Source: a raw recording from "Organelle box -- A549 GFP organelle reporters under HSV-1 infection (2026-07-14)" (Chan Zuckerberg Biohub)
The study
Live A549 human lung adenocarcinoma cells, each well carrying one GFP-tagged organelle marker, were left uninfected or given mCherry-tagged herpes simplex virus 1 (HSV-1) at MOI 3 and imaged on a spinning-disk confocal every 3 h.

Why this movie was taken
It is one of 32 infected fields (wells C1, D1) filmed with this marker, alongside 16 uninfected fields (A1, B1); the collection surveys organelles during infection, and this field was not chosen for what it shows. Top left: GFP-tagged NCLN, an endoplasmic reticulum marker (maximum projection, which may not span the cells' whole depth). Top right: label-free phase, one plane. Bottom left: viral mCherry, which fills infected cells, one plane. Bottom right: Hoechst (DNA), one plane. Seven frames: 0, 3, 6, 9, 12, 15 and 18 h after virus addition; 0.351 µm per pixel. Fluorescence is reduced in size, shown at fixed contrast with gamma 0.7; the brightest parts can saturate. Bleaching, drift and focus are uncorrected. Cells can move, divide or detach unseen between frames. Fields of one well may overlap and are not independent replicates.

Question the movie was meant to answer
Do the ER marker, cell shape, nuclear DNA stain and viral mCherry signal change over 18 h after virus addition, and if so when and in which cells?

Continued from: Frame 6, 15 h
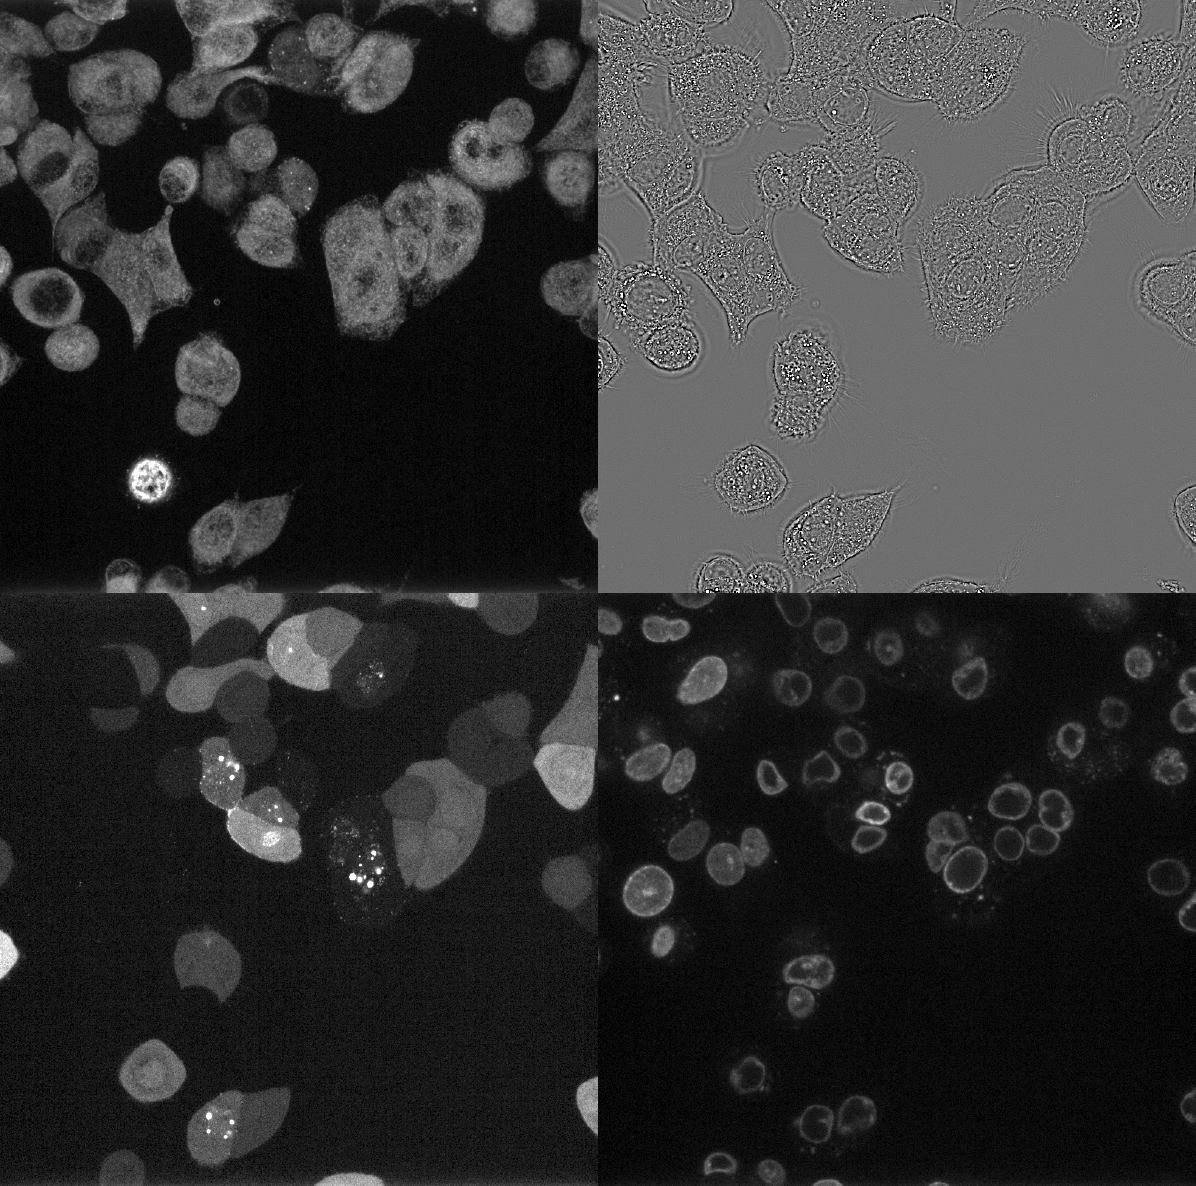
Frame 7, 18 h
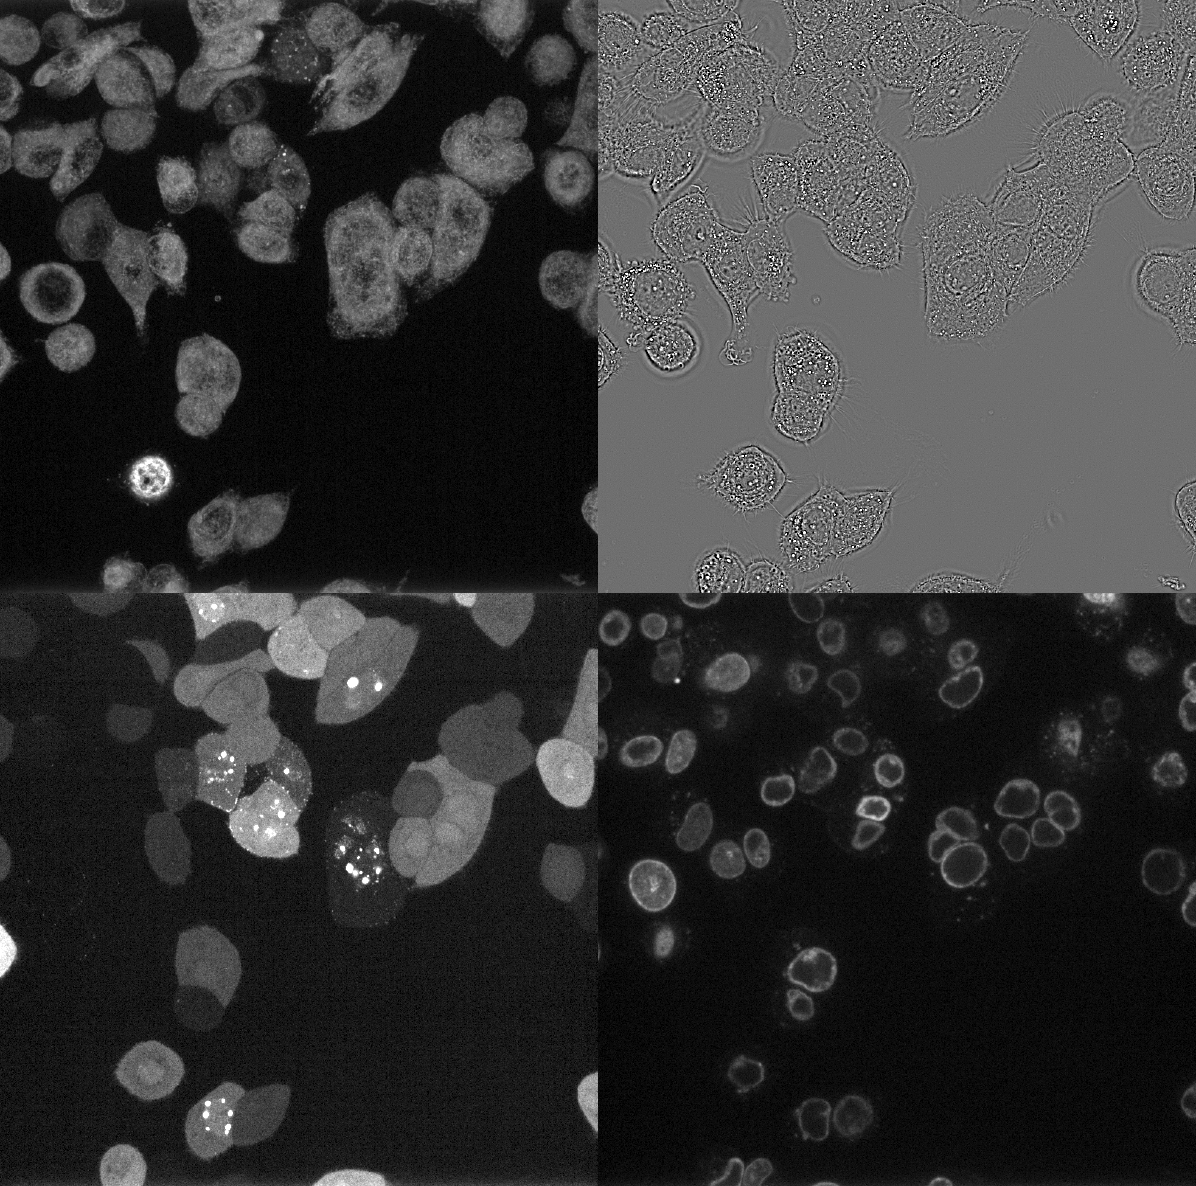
Infection now reaches most of the sheet, about three quarters of the NCLN area, and much of the remaining lag is closing. The punctate, nearly reporter-free cell at the upper sheet edge has gained strong diffuse mCherry, keeps two large puncta, and has spread into an angular shape with streaky NCLN, again separating infection from rounding. The speckled, three-nucleus body now has large puncta over all three nuclei, and its slight diffuse signal fills the shared outline evenly, which supports a joined cytoplasm.

In one pair, a sharp mCherry difference has levelled out while two nuclei remain. The brighter cell fell as the dimmer rose, while other bright sheet cells did not fall. This favours cytoplasmic mixing after fusion, although the dimmer partner was already brightening and height changes could contribute.

Rims around dark interiors are clearer in the island pair's nuclei, whose smaller cell is now faintly positive. One mCherry-negative sheet nucleus has also darkened inside, so clearing may precede detectable reporter, although focus matters. The large-nucleus cell remains negative and textured.

A negative cell has retracted into a thin tail. Over 18 h, reporter, nuclei and cell spreading all changed together across the field; NCLN dimmed and followed cell shape, without a shared ER rearrangement.

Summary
HSV-1 enters A549 cells, expresses its genes and replicates DNA in the nucleus, where it is known to push host chromatin toward the rim (PMC5378911); its glycoproteins are made in the ER. At 0 h the cells form a flat sheet and a small island, with textured nuclei and NCLN throughout the cytoplasm. No reporter appears by 3 h, although cells are already moving and retracting. By 6 h four cells show faint mCherry while gaps open widely in the sheet. At 9 h these four are much brighter, others join them, and several nuclei have become Hoechst rims around dark interiors, consistent with viral replication compartments. From 12 to 18 h reporter and rims spread to most cells, and bright mCherry puncta grow inside some nuclei. Cells gather into compact groups; some round up while others stay angular or spread again, and a few neighbours may fuse. The asynchrony could reflect differing virus dose, start time or cell-to-cell spread; onset differences of over 3 h are known in HSV-1 cultures (PMC5671993). About a fifth of nuclei still lie in mCherry-negative cells at 18 h.

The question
Largely yes. Viral mCherry is absent at 0 and 3 h, faint in four cells at 6 h (3% of the NCLN area), then covers 19, 46, 69 and 77% of that area at 9, 12, 15 and 18 h. Nuclear DNA stain shifts from textured to rim-like in about half of nuclei, mostly in mCherry-positive cells, with exceptions; in three uninfected fields rim-like nuclei stay at about 6% or fewer. Hoechst also dims early and beyond the uninfected level, though focus may contribute. Cells retract: NCLN-covered area falls from 60% to 35% of the field, mostly by 12 h and including negative cells, while uninfected fields spread. Retraction therefore belongs to the infected wells, but it precedes the reporter, so viral gene expression is not shown to be its cause. Median NCLN signal falls by about 46%, against 12 to 20% in uninfected fields, so bleaching alone is unlikely; mCherry-positive cells are no dimmer than negative ones, leaving the cause open. NCLN shows no shared rearrangement, and the clumped ER of one island cell predates mCherry and has a lookalike in an uninfected field.

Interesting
1. Nuclear puncta without much diffuse reporter. One sheet cell has speckles inside a cleared nucleus at 9 h, large puncta by 12 h, yet little diffuse mCherry at 18 h. The puncta could be viral assemblies or aggregates, as seen with some tagged capsid proteins (PMC3432071); their nuclear position is clear in one plane, their identity is not. Test: z-stacks with staining for ICP8 and capsid protein.

2. Possible fusion. The speckled cell and a neighbour with two nuclei share one NCLN outline from 12 h, with puncta over all three nuclei and even diffuse signal by 18 h. In another pair, a sharp mCherry boundary at 15 h is gone at 18 h, the brighter cell having fallen as the dimmer rose. Overlap or late expression could still contribute; confidence is moderate. Test: image every few minutes with a membrane marker, mix differently labelled cells, or block the viral fusion protein gB.

3. A lagging large-nucleus cell. It stays mCherry-negative with textured chromatin and a dark, NCLN-free nucleus about twice the typical area at 18 h, while many neighbours are infected. It could have escaped entry, restricted the virus or simply be late; the lag is clear, its cause unknown. Test: stain for ICP4 and viral genomes, and follow such cells longer.

